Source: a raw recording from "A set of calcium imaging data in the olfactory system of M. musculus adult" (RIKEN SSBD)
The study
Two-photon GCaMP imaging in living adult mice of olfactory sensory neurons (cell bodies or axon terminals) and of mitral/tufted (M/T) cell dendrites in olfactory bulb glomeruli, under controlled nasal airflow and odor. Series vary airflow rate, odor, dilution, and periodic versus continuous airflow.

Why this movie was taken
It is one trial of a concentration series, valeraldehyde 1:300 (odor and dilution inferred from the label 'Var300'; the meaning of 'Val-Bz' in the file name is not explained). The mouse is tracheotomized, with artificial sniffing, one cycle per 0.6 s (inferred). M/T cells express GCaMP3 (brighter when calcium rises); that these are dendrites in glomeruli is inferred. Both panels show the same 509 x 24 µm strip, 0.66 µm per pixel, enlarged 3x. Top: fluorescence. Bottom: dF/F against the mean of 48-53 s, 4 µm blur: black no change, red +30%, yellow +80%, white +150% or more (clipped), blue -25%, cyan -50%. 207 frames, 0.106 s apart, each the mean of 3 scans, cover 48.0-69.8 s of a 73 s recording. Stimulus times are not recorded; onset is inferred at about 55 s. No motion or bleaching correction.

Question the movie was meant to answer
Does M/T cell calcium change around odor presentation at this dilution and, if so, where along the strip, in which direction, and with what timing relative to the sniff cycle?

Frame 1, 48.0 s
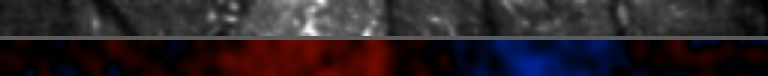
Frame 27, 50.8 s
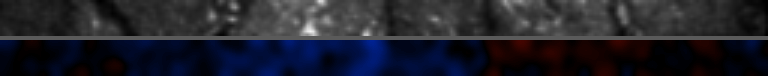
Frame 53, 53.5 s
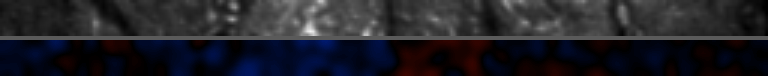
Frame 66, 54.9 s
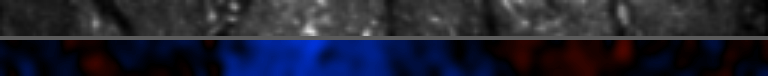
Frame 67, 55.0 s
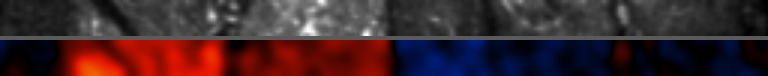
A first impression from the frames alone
Relative sniff timing contracts on one side and lengthens on the other, then stays changed. Frames, as measured in the notes: behind the bright territory, the middle one lags about 0.18 s before odor, 0.10 s during it and 0.3 s late; the far one lags about 0.29 s, then about 0.48 s in both later periods. So bright and middle move toward synchrony during odor while the far tufts move away, and the late spacing differs from both earlier states. Odor-evoked phase shifts are known in putative mitral cells. A shift lasting many seconds after the middle tufts lose their excitation is less expected. Inference: odor leaves a lasting change in sensory drive or inhibition. Calcium decay, changed waveform and coarse sampling (about 6 frames per cycle) could bias the lags.

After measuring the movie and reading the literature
Neighbouring smell units change sniff timing after odor
In one recording from one mouse, four neighbouring smell-processing units that already pulsed with each sniff all changed their timing at a single odor onset, and the timing differences between them had still not fully returned up to about 15 s later.

What cannot be tested comes first: there is one movie, one mouse and one odor onset, with no blank, repeat, pump record or odor-valve record. Cause and mechanism are therefore untested.

What is seen is solid. Mitral/tufted dendrites in four territories pulse with the artificial sniff before odor, each at its own time. The middle lags the bright one by 0.177 s and the far one lags it by 0.290 s. During odor these become 0.102 and 0.482 s; late, 0.27-0.33 and 0.45-0.48 s, with errors below 0.01 s. All 18 narrow columns in the middle and far territories agree in direction, and trend degree barely matters. Cross-correlation and single peaks agree; pre-odor scatter is at most 0.005 s and injected shifts are recovered. Motion, repeated frames and saturation do not explain it. Frame averaging or excerpting would affect all territories alike.

A lag does not say who moved. On a clock extrapolated from before odor, 4 of 4 territories shift during odor: three advance by 0.10-0.17 s and the far one is delayed by 0.09 s. Late, only the far one, 1 of 4, is back within 0.03 s. Bright stays about 0.2 s early, left 0.11-0.15 s, middle 0.07-0.10 s. Without any clock, far behind middle goes 0.114, 0.381, 0.181, 0.151 s, mostly recovering, but left-to-far recovers only partly. So the first reader's 'far moves away' holds during odor but probably not later. A pump phase slip could still change this; a clock at 1.684 Hz, outside the fitted 95% ranges, would leave left and middle unmoved in late1.

The preferred explanation is that odor-driven input at another phase adds to each airflow rhythm. For it: the middle unit's added vector keeps one phase while shrinking. Against it: the middle unit's late mean is below its pre-odor level, the bright unit's change grows rather than fades, and vector sizes depend on frequency. Changed indicator decay would add about 0.03 s, too little alone, though deconvolution was not run. Residual odor, an off-response and a lasting circuit change cannot be separated; mean levels change again near 61.5-62.5 s.

The nearest paper opened, PMC4672005, shows within-sniff timing of mitral/tufted responses changing with concentration and adaptation. What remains is the simultaneous, separate time course in four neighbouring territories in one trial. The likely source, Iwata et al. 2017, and Patterson et al. 2013 on odor afterimages could not be read, and either may already report it. I score it as a new case of a known kind.

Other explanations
1. Measurement error, windowing or trend. Against: null scatter <=0.005 s, three methods, 18 of 18 columns. <2%.
2. Projection, averaging or excerpting. All territories share the same frames, so dropped frames, three-scan averaging or a wrong start time shift all alike; within-frame scan delay is under one scan (about 0.035 s) and constant, so it cancels in a change of lag. dF/F normalisation does not alter phase and the grey panel was used. Smoothing cannot create steps at borders. <2%. It does limit waveform detail (about 6 frames per cycle).
3. Pump rate or phase change. Cannot alter lags but can alter who moved. A clock at 1.684 Hz would leave left (-0.02 s) and middle (-0.01 s) unchanged in late1 and make far late by 0.06 s, closer to the reader's version. That lies outside the pre-odor 95% range and the late fitted range (1.669-1.676 Hz), but an unrecorded phase slip would not show in frequency. About 10% for the attribution.
4. Indicator kinetics alone. A fixed linear filter cancels. Slowing a single exponential from 0.2 to 0.8 s adds 31 ms, less than the observed lag changes of 75-193 ms. Deconvolution not run. About 5%.
5. Scattered light or neuropil. Flat phase inside territories argues against. However, during odor the bright rhythm is nearly in phase with left (lag -0.006 s, weight 1.12 in dF/F), so shared signal then is not fully excluded. Late it would need an inverted original rhythm. About 7%.
6. Motion or focus: <=0.03 px sniff-locked. <3%.
7. Lasting circuit change, distinct from residual odor or off-response: about 10%, not separable here.

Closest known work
Nearest opened: PMC4672005 (passages). Same: timing of mitral/tufted responses within a sniff, measured as relative latency by cross-correlation, changes with odor concentration and adaptation. Differs: spikes in awake mice during odor; no simultaneous neighbouring glomeruli and no post-odor relative phase in the passages read. Left as new: the simultaneous, separate time courses of phase in four neighbouring territories, in one trial.
- PMC7378796 (opened, passages): sniff-locked calcium and voltage in sensory and mitral/tufted cells; phase depends on cell type and brain state. Differs: no odor-driven lasting phase change in the passages read.
- PMC3432043 (opened, passages): odor changes respiration-locked membrane potential and discharge. Differs: single rat cells.
- PMC3610170 (opened, passages): sniff-resolved mitral/tufted calcium imaging. Differs: passages read treat amplitude and sniff timing.
- PMC6597857 (opened, one passage): inhalation-linked latencies across cell types. Differs: single inhalations.
- PMC12506969 (opened, reference list only): airflow sensing; used only for the Iwata citation.
Not opened: Iwata et al. 2017 (no PMC text found); PMC3761593, Patterson et al. 2013, 'Odor representations in the olfactory bulb evolve after the first breath and persist as an odor afterimage' (not in open collection; cited). Either could contain this result.

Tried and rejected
- Repeated frames, saturation, sniff-locked motion: not the cause.
- Fit noise, trend degree, frequency error, choice of pixels: lags survive all.
- My first wording that the lasting difference is confined to the bright unit: too strong. Left also stays advanced (-0.11, -0.15 s), and left-to-far lag stays 0.08-0.13 s longer.
- The reader's statement that far itself moves away and stays: holds during odor; late it is not supported on the extrapolated clock (-0.06 to 0.00 s in late1 and -0.07 to +0.01 s in late2 over the 95% frequency range), but is not excluded if the pump slipped.
- One common added component everywhere: rejected; vector changes differ in phase between territories.
- G0 and G5 have almost no pre-odor rhythm, so no shift can be measured for them.
- Not done: deconvolution, repeats, blanks.

